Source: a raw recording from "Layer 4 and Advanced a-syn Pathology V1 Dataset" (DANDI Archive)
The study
Alpha-synuclein preformed fibrils, which seed Lewy-like aggregates, were injected into mouse primary visual cortex (V1). Neuronal calcium was then imaged in vivo, in layer 4 (3-6 months after injection) and, in another mouse line, at an advanced stage of pathology.

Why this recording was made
It is one of many, collected to follow V1 activity after injection. It is a spontaneous activity run in a live Scnn1a-Cre:GCaMP8s mouse, 3 months after injection; the file does not say whether this mouse got fibrils or was a control. Two-photon imaging of GCaMP8s, targeted mainly to layer 4 excitatory neurons; it brightens when they fire and does not label aggregates. Left: fluorescence at fixed contrast. Right: dF/F in the same field, against each pixel's 30th percentile in this clip, black 0% to white +78%; fine speckle is noise and embossed edges are tissue motion. The clip is an excerpt (raw frames 687-1286 of 3000, taken at 10 Hz), 4 raw frames averaged per frame, so 0.4 s apart, 0 to 59.6 s. Frames were rigidly aligned and smoothed; bleaching was not corrected. Scale not recorded; the view may be rotated or mirrored.
Question: which cells, if any, change in brightness during the minute, when, and are the changes isolated or shared?

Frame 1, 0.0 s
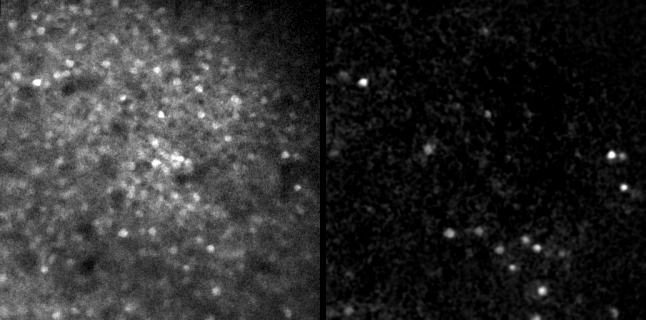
These are mainly layer 4 excitatory neurons of mouse V1, the cortical layer that receives strong visual input from the thalamus and passes it on, largely to layer 2/3. When such a neuron spikes, calcium enters through voltage-gated channels, binds GCaMP8s and brightens the soma; the signal then fades over a few hundred milliseconds or longer as calcium is cleared, so each 0.4 s frame blurs individual spikes into a burst-level readout. With no stimulus, firing reflects ongoing thalamic and recurrent cortical drive and the animal's arousal. The study asks whether alpha-synuclein seeding alters this activity, but this mouse's treatment is unknown, so nothing here can be assigned to pathology.

At the start the network is sparsely active. Roughly a dozen soma-sized spots stand above their own baselines, among them one strong cell in the brighter tissue, a few near one edge, and a loose group in the dimmer tissue, while most neurons and the surrounding neuropil stay near baseline. The crowded bright somata in the middle of the field are nearly silent in dF/F, so their brightness probably reflects indicator level or resting calcium rather than current firing. Several cells being elevated together could mean shared drive or chance overlap of decaying transients; one frame cannot distinguish these.

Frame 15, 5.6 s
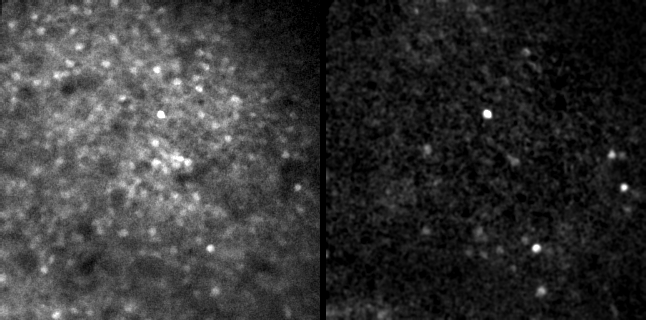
The starting activity decays cell by cell rather than as a group. The strong neuron in the brighter tissue falls to about half by 2 s and is nearly at baseline by 3.6 s, as expected if it stopped firing and cleared its calcium. Most of the loose group in the dimmer tissue also fades, but one member dips until 1.6 s and then climbs steadily to its highest level at 5.2 s, while another peaks at 0.8 s and declines slowly. Near the edge, one cell holds an almost constant level and another slowly declines. Over 5 s outlasts a single GCaMP8s transient, so these cells are probably firing repeatedly, although slow calcium handling or a small focal shift could contribute.

From 4.0 s a neuron near the crowded central cluster, only faintly elevated at the start, brightens abruptly, is near its peak by 4.4 s and stays there at 5.6 s, suggesting a burst or continued spiking. Its immediate neighbours do not match it. One weaker cell brightens again, and a faint diffuse rise appears around the same time with little loss of sharpness, perhaps shared neuropil input, though slight motion could add to it. So far the strong events look isolated, with at most a weak shared component.

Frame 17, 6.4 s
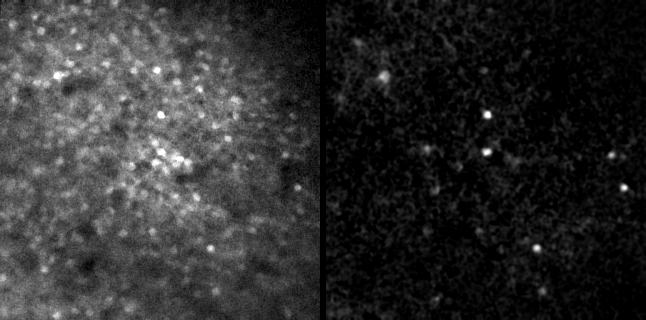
Two neurons that had been quiet switch on within the same 0.4 s frame, between 6.0 and 6.4 s. One sits at the edge of the crowded central cluster, the other far off in the brighter tissue. Such a fast rise fits a short burst of spikes admitting calcium faster than it is cleared. The cluster cell's bright neighbours do not rise with it, so this group is not firing as a unit, although at least one member can be recruited.

The neuron that switched on earlier near the cluster stays high but begins to dim, as does the persistent cell in the dimmer tissue, suggesting less firing; the edge cells remain elevated. The faint diffuse signal falls as the two new cells brighten, so they do not ride on a field-wide rise. Their shared timing could be common input to a few cells or coincidence, and slight tissue movement may contribute to the diffuse drop.

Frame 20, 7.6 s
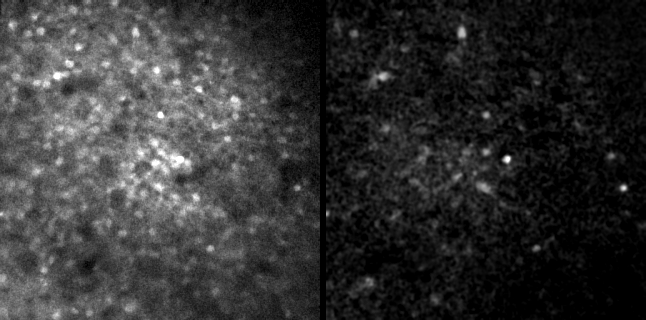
Activity spreads from one member of the central cluster to another, with a short overlap. The cluster-edge neuron that switched on by 6.4 s peaks at 6.8 s and drops to a little over half of that by 7.6 s, as expected after a brief burst while calcium is cleared. As it fades, a nearby cluster neuron, barely elevated at 6.8 s, rises at 7.2 s, when both are bright, and is the strongest cell there by 7.6 s. This staggered order fits separate firing better than a synchronous burst; one cell could be driving the other, but 0.4 s sampling cannot show it.

The earlier responder near the cluster and the persistent cell in the dimmer tissue keep decaying, whereas one edge neuron stays high. The cell in the brighter tissue remains elevated, and another distant neuron there brightens by 7.6 s. A weak diffuse rise spreads around the cluster from 7.2 s, possibly shared neuropil input, although streaky shapes there suggest tissue or focal movement contributes.

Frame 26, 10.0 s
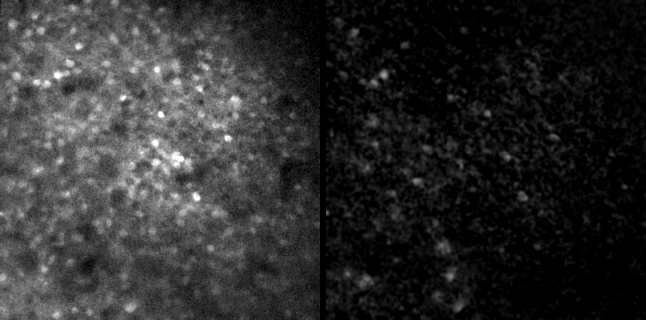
The network quietens, mainly because the strongest neurons stop firing and clear their calcium. The cluster neuron that peaked at 7.6 s is still bright at 8.0 s, at about half its peak from 8.8 s and faint by 9.6 s. The long-active edge neuron follows almost the same course and is nearly at baseline by 10.0 s. The distant cell that brightened at 7.6 s is also mostly gone by 8.8 s. These overlapping declines may reflect a shared loss of drive, but separate bursts ending close together would look similar.

Other cells do not follow. In the brighter tissue, one neuron stays elevated while its immediate neighbour rises to nearly match it by 9.2-9.6 s, then both weaken slightly, so adjacent cells can be co-active here. Several soft-edged spots in the dimmer tissue persist or strengthen by 10.0 s, possibly modest firing or out-of-focus cells. The diffuse rise is widest at 8.0 s and largely gone by 8.4 s; such a brief, broad change could be neuropil input or a focal shift.

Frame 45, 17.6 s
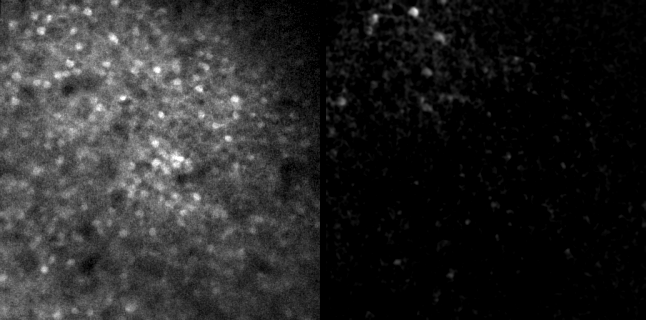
Until 16.4 s the network stays sparsely active, then the pattern changes abruptly across the field. The adjacent pair in the brighter tissue strengthens together at 10.8-11.2 s and weakens unevenly to a faint residue, as expected if their firing tapers off. Two neighbouring neurons beside the central cluster are briefly elevated at 13.2-13.6 s, and a lone neuron in the brighter tissue weakly at 16.4 s, while the main cluster stays mostly quiet.

From 17.2 s several somata in one corner of the brighter tissue rise, one of them from baseline to among the brightest cells in the field by 17.6 s. The diffuse signal around them barely changes, while the rest of the field drops by 7-9%, and the long-lasting spots in the dimmer tissue, already weakening, nearly vanish. Shared local input could recruit such a group, and reduced drive could quieten the rest. However, a widespread loss that spares one corner also fits a tilt or depth shift, probably from animal movement. The joint loss of the soft-edged spots makes focus a stronger candidate for their persistence, so this is not yet secure evidence of synchronous firing.

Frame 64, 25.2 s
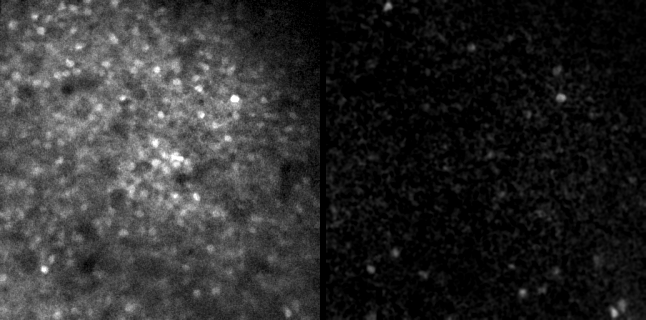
The corner group of 17.6 s breaks up into separate cells, which argues against a sustained synchronous burst. The strongest soma of that moment falls to half by 18.8 s and lingers weakly, while another at the tissue's edge peaks at 18.8 s and stays bright until 24.4 s, with a dip at 20.4 s, then weakens, probably through repeated firing. Two nearby neurons take turns, though modestly: one peaks at 18.8 s and fades, the other leads at 21.2-21.6 s, and the first is bright again at 22.8-24.0 s. That alternation is hard to explain by a focal shift, which would tend to move neighbours together.

Meanwhile the diffuse signal outside the corner climbs back over several seconds and the background evens out by 25.2 s, supporting a tilt or depth shift as part of the 17.6 s change. Across the brighter tissue, a separate neuron rises by 22.8 s and remains high. Compact spots in the dimmer tissue emerge from about 21.6-22.8 s and strengthen to 25.2 s; their gradual, joint return fits recovering focus, though renewed firing probably contributes to the strongest.

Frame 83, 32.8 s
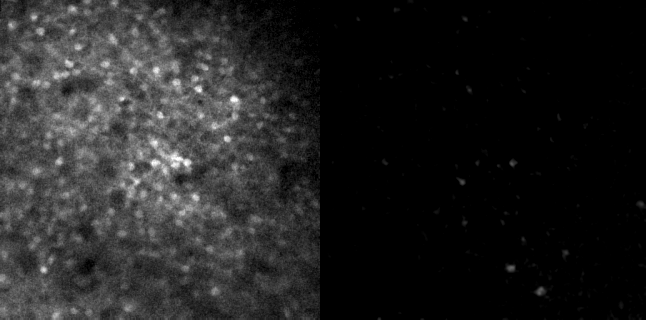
Until 28.8 s the network keeps firing sparsely, cell by cell; then a field-wide disturbance masks it. The neuron that had stayed high in the brighter tissue weakens by 26.4 s and partly recovers by 28.8 s, while a distant cell in the dimmer tissue peaks at 28.0-29.2 s. Such mismatched courses suggest separate bursts. An adjacent pair at the dimmer tissue's corner stays bright together until 29.6 s, through joint firing or a shared focal position.

At 29.2 s the somata blur and the diffuse signal rises; they sharpen briefly and blur again at 30.0-30.4 s, when the corner pair fades. The whole field then loses about 17% of its signal by 31.6 s, although the somata are sharper again. Blur followed by a shared loss points to brain movement and a changed depth, although reduced neuropil input or a blood-volume change could contribute to the dimming. During this drop a lone spot beside the central cluster is visible at 30.8-32.4 s. Two spots in the dimmer tissue rise at 32.4 s and persist at 32.8 s with weaker ones near the cluster, possibly from local firing, though cells newly brought into focus would look the same.

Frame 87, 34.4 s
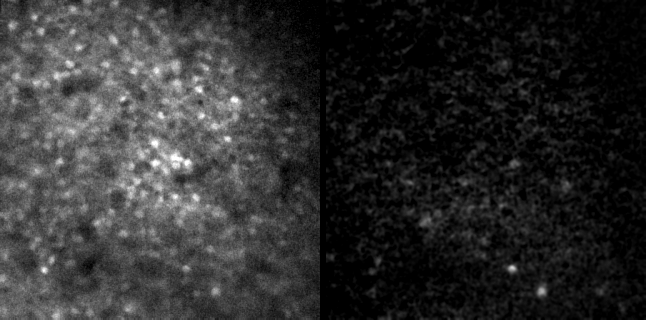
The whole field comes back from its loss, and two neurons in the dimmer tissue stand out above that shared recovery. Nearly everything else stays below baseline until 33.6 s. The diffuse signal then rises at 34.0 s, strongly around these two cells, and covers most of the field by 34.4 s. A rise this broad could be returning neuropil input, but several somata in the brighter tissue soften at 34.4 s, so brain movement through the focal plane probably contributes, as at 30.4 s.

The two neurons dip slightly at 33.2-33.6 s, then brighten together at 34.0 s and stay bright. Because they rise more than their surroundings and stay compact, some renewed firing is likely, but their shared timing may simply come from the field-wide shift. The weaker spots near the central cluster mostly fade by 33.6 s, and only one cell there reappears clearly, which weakens my earlier reading of them as local firing.

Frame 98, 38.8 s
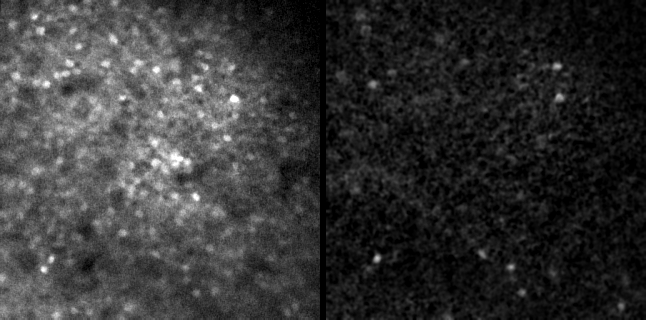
Firing shifts from the two dimmer-tissue neurons to a scattered set of cells that switch on at different times. One of the pair fades first and is nearly lost by 36.8 s, while the other stays strong until 36.0 s and lingers faintly to 38.8 s. These unequal decays support separate firing on top of the shared rise at 34.0 s.

In the brighter tissue, a neuron is up by 36.0 s, strongest around 38.0 s, then weakens. Across the tissue, another rises from 36.8 s, and a nearby cell joins it by 37.6 s, both staying up at 38.8 s. A neuron in the dimmer tissue climbs from 36.8 s to a sharp peak at 38.0 s, probably a burst, while its bright neighbour barely changes. Such staggered courses are poorly explained by one focal shift.

The diffuse signal falls at 34.8 s, fluctuates, and becomes broad and even by 38.8 s. Returning neuropil input or settling focus could explain this, but several cells brightened before it, so it did not create their signals.

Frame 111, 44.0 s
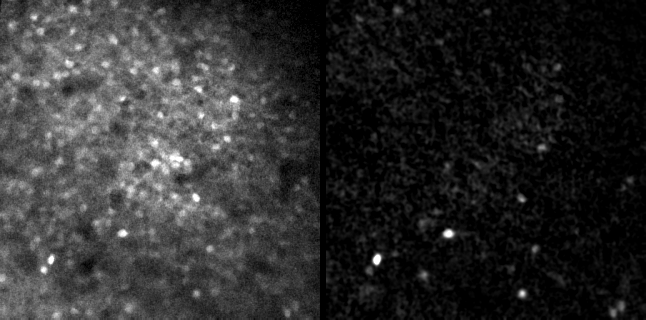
Three neurons in the dimmer tissue now dominate, recruited in overlapping steps. The one that probably burst at 38.0 s is lower at 38.8 s, jumps to the top of the dF/F range at 39.2 s and stays there to 44.0 s. Its bright neighbour gains far less, so focus alone is a poor explanation. A second neuron steps up in the same frame, 39.2 s, sags by 40.8 s, steps up again at 41.2 s and reaches saturation by 42.0 s. A third jumps with it at 41.2 s, peaks at 42.0-42.4 s and then slips. These shared steps could be common input to a few cells or coincidence. Elevation lasting over 4 s implies repeated spiking, or unusually slow calcium clearance; saturation hides any modulation within the plateaus.

Elsewhere, a neuron at the edge of the central cluster also rises at 39.2 s, peaks around 40 s and returns by 44.0 s. Two nearby cells in the brighter tissue dip, recover by 41.2 s and fade together by 43.6 s, so shared input or a small focal shift could link them. The diffuse signal falls by 44.0 s while the two strongest neurons stay high, so their activity is local, not field-wide.

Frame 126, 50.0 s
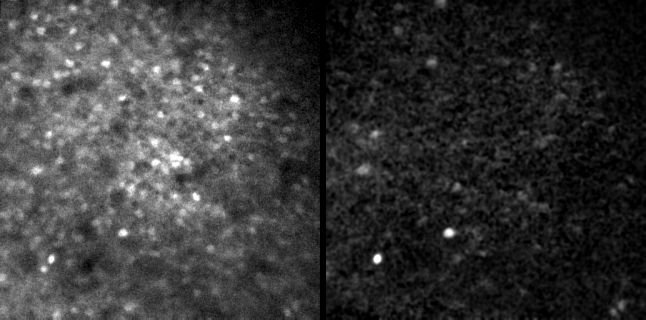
The three dominant dimmer-tissue neurons now part ways, so they were not held up by one shared drive. The third fades first, weaker by 44.8 s and lost by 46.8 s, as its calcium clears. The second declines to a faint residue by 47.2-48.0 s, begins to recover at 48.8 s and is back at the top of the range by 49.2 s, probably through renewed firing. The first stays bright throughout, now over 10 s in all; repeated spiking is likely, but a lasting calcium elevation in this one cell cannot be excluded.

At 46.8-47.2 s nearly the whole field dips, the first neuron included, so reduced neuropil input or a focal shift contributes there. A neuron in the brighter tissue rises against this dip, brightest at 47.6-48.0 s, which suggests its own firing. By 48.0 s the first neuron has recovered while the second is still low, which supports a cell-specific decline. By 50.0 s several softer cells in the brighter tissue appear with a broad diffuse rise; the second neuron's recovery began earlier, but theirs could reflect shared input or focus.

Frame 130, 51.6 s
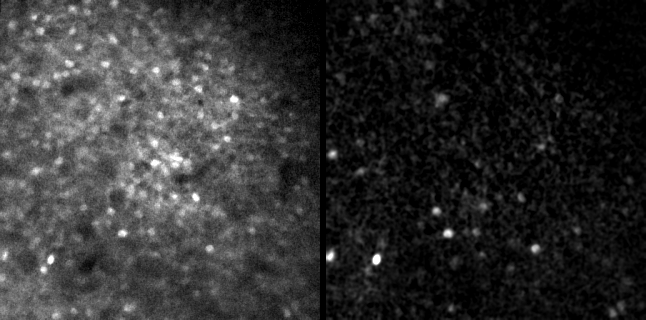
Activity spreads to new neurons in two steps while the two strong dimmer-tissue cells keep signalling. A neuron at the edge of the brighter tissue switches on between 50.0 and 50.4 s, stays bright to 51.2 s and then weakens, as expected of a short burst. A softer nearby cell strengthens at the same time and, joined faintly by its neighbour at 50.8 s, has mostly faded by 51.6 s.

Three other neurons, well separated in the dimmer tissue, then rise on overlapping schedules. One beside the second strong neuron builds from a weak signal at 50.8 s; the other two are faint at 51.2 s. All three are clear by 51.6 s, probably through firing. The diffuse signal falls as they brighten, so a shared neuropil rise does not explain them. Common input to a few cells could, but a small depth shift might lower the background and sharpen somata together. The strong neurons change little, which argues against focus as the whole cause.

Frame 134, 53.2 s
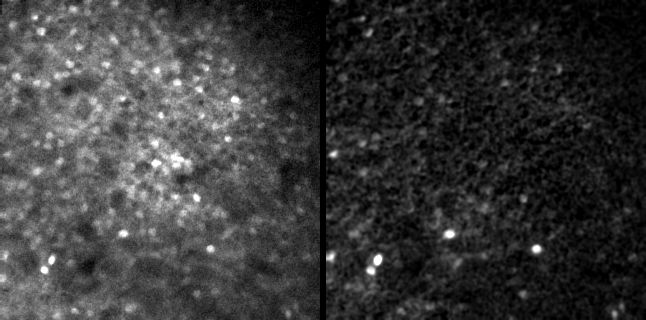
Three neurons in the dimmer tissue, two of them far apart, jump together at 53.2 s. The second strong neuron and one of the scattered cells recruited by 51.6 s both dim by 52.0-52.4 s, stay modest at 52.8 s, then brighten sharply. The bright neighbour of the long-active first neuron, which had mostly stayed low, begins rising at 52.8 s and is strong by 53.2 s. Calcium entry from near-simultaneous bursts, perhaps through common input, could explain this, but three cells in one frame could also be coincidence.

A textured diffuse rise arrives at 53.2 s too, bringing the field to its highest level so far, so a neuropil rise or slight movement adds to the synchrony. It is an unlikely sole cause: the three cells gain well beyond their surroundings, the neighbour and the second strong neuron started up earlier, and the cell beside the second strong neuron fades progressively and is nearly lost as the others jump. The first neuron still looks saturated, hiding any change. A close pair in the brighter tissue peaks weakly at 52.4 s, then subsides.

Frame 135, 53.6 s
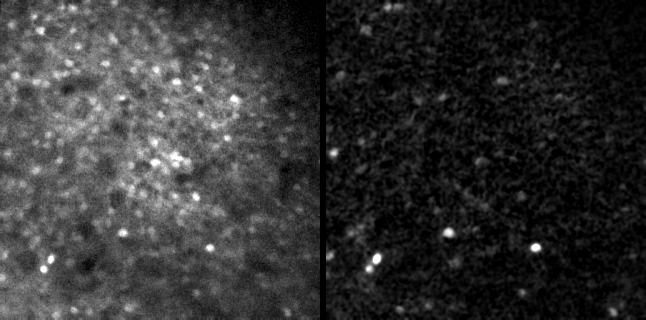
The shared event at 53.2 s is already loosening, and its members decay unequally. The neighbour of the long-active first neuron dims within 0.4 s, and one of the two isolated dimmer-tissue neurons, the one nearer the central cluster, falls modestly. The more distant one stays near its peak. Calcium clearance after brief bursts would explain the fading cells, with probably more spikes or continued firing in the one that holds. The first neuron still looks saturated.

The textured diffuse signal drops across most of the field, yet all three recruited somata stay well above it. This strengthens the case that their jump was cellular firing, not just a neuropil rise. The bright cells shift slightly in the same direction, so small brain movement probably contributes to the diffuse drop and perhaps to the modest dimming.

At the far edge of the brighter tissue, two adjacent cells become weakly visible, too faint in one frame to separate firing from focus.

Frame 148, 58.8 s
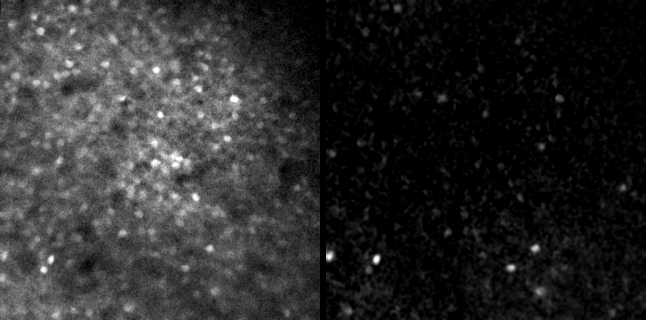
The dimmer-tissue event resolves into separate decays, and a larger group is recruited in the brighter tissue. At 54.4 s five separate neurons there rise within one 0.4 s frame, with a diffuse rise of about 5% around them but not in the far corner. Near-simultaneous bursts, perhaps through common local input, are likely because the somata stay sharp and decay unequally; a slight tilt could add to it. Of two neighbours in the group, one leads at 54.4 s, the other at 54.8 s.

At 56.0 s one group member brightens again, a separate neuron there peaks and the far-edge pair brightens, this time with a field-wide rise; only one of the pair stays strong at 57.2 s.

The long-active first neuron's neighbour is nearly lost by 55.2 s, and the isolated cell nearer the cluster fades steadily. The more distant cell stays bright until 58.0 s, probably through continued firing, as does the first neuron. The neuron at the field's edge near it dips at 53.6-54.4 s and recovers by 55.2 s.

At 58.0 s the somata blur. A compact neuron then appears in the dimmer tissue at 58.4 s beside a softer one that soon fades, and the diffuse signal collapses elsewhere by 58.8 s, so a depth shift probably contributes.

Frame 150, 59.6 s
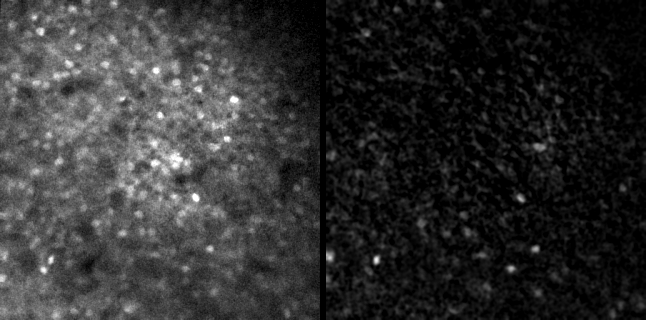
One neuron just below the central cluster switches on between 59.2 and 59.6 s. It was only faintly raised before and its soma now stands out sharply, probably because a short burst let calcium in. Two compact neurons in the dimmer tissue follow different courses: one dims by 59.2 s and then roughly holds, while the other stays strong until 59.2 s and then weakens slightly. The softer cell nearby fades. Such unequal decays fit separate firing and clearance. The long-active first neuron is still raised but has come off its ceiling and is declining, and its neighbour at the field's edge dims.

The diffuse signal partly returns from 59.2 s with a streaky texture, so tissue movement probably contributes. Several weak spots below the cluster and an elongated one above it are therefore not secure firing.

Over the minute, most strong events belonged to single neurons or a few cells on staggered schedules. The five-neuron rise at 54.4 s is the best candidate for shared firing, ahead of the three-cell jump at 53.2 s; the changes around 17.6, 29.2-34.4 and 58.0-58.8 s are confounded by motion, whereas several other broad rises came without blur.

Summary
Spiking layer 4 neurons admit calcium through voltage-gated channels, and GCaMP8s reports it until the calcium is cleared. Without a stimulus, thalamic and recurrent cortical input probably drives this firing. Activity stayed sparse and moved from cell to cell. About a dozen neurons were elevated at 0 s and followed separate courses; neurons in and near the central cluster then took staggered, overlapping turns at 4-8 s, and a quieter period followed around 10 s. Neighbours alternated modestly in the brighter tissue at 18.8-24 s. Two dimmer-tissue neurons were prominent at 34.4 s. From 39.2 s another stayed bright to the end, dipping with the field at 47.2 s and declining in the last second; two companions stepped up with it or with each other at 39.2 and 41.2 s, then parted. Three neurons jumped together at 53.2 s, five others in the brighter tissue at 54.4 s, and a cluster-edge neuron switched on at 59.6 s. Field-wide changes at 17.6, 29.2-34.4 and 58.0-58.8 s, and perhaps 47.2 s, probably include brain movement or depth shifts. The mouse's treatment is unknown, so none of this can be tied to alpha-synuclein.

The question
The movie answers this partly. Scattered neurons in both tissue regions and at the cluster edge brightened, mostly singly or in small groups on overlapping schedules. Isolated changes are clear at 6.4-7.6 s in the cluster, at 18.8-24 s in alternating neighbours, and at 42.4-50.0 s, when three strong cells parted ways. The best shared event is at 54.4 s, when five brighter-tissue neurons rose within 0.4 s, more than expected if the cells' onsets were unrelated. The three-neuron jump at 53.2 s and the small joint steps at 39.2 and 41.2 s could be coincidence, and the pairing at 34.4 s followed a disturbance. Whether neuropil changed across the field cannot be settled: motion accompanied the largest changes, but several broad rises, as at 50-51 s, came without lasting blur. Averaging to 0.4 s also hides precise synchrony.

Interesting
1. One dimmer-tissue neuron stayed elevated for about 20 s (39.2-59.6 s) while a bright neighbour mostly did not. This could mean sustained firing, slow calcium clearance or a stressed cell. I am confident it is cell-specific, but not of the cause. Targeted electrical recording during imaging would separate firing from calcium handling.

2. Several dimmer-tissue sites active at 0 s reappeared in changing combinations: two at 32.4-34.4 s, one from 39.2 s, one at 51.6 s, and the first two again at 58.4 s. They could belong to a loosely recurring ensemble, but the two that returned together did so just after the blurs at 29-31 and 58 s, so depth shifts may have brought them back into focus. Confidence is low. Motion-corrected volumetric imaging over all 3000 frames, compared with time-shuffled traces, would test this.

3. Many bright central somata showed little dF/F, although an edge member was repeatedly active (around 40, 44.4, 51.2 and 59.6 s). High indicator expression, raised resting calcium or steady firing absorbed into the baseline could explain this. The contrast is fairly secure, the cause uncertain. Calcium-lifetime imaging, visual stimulation and post-mortem phospho-synuclein staining of the same cells would help.

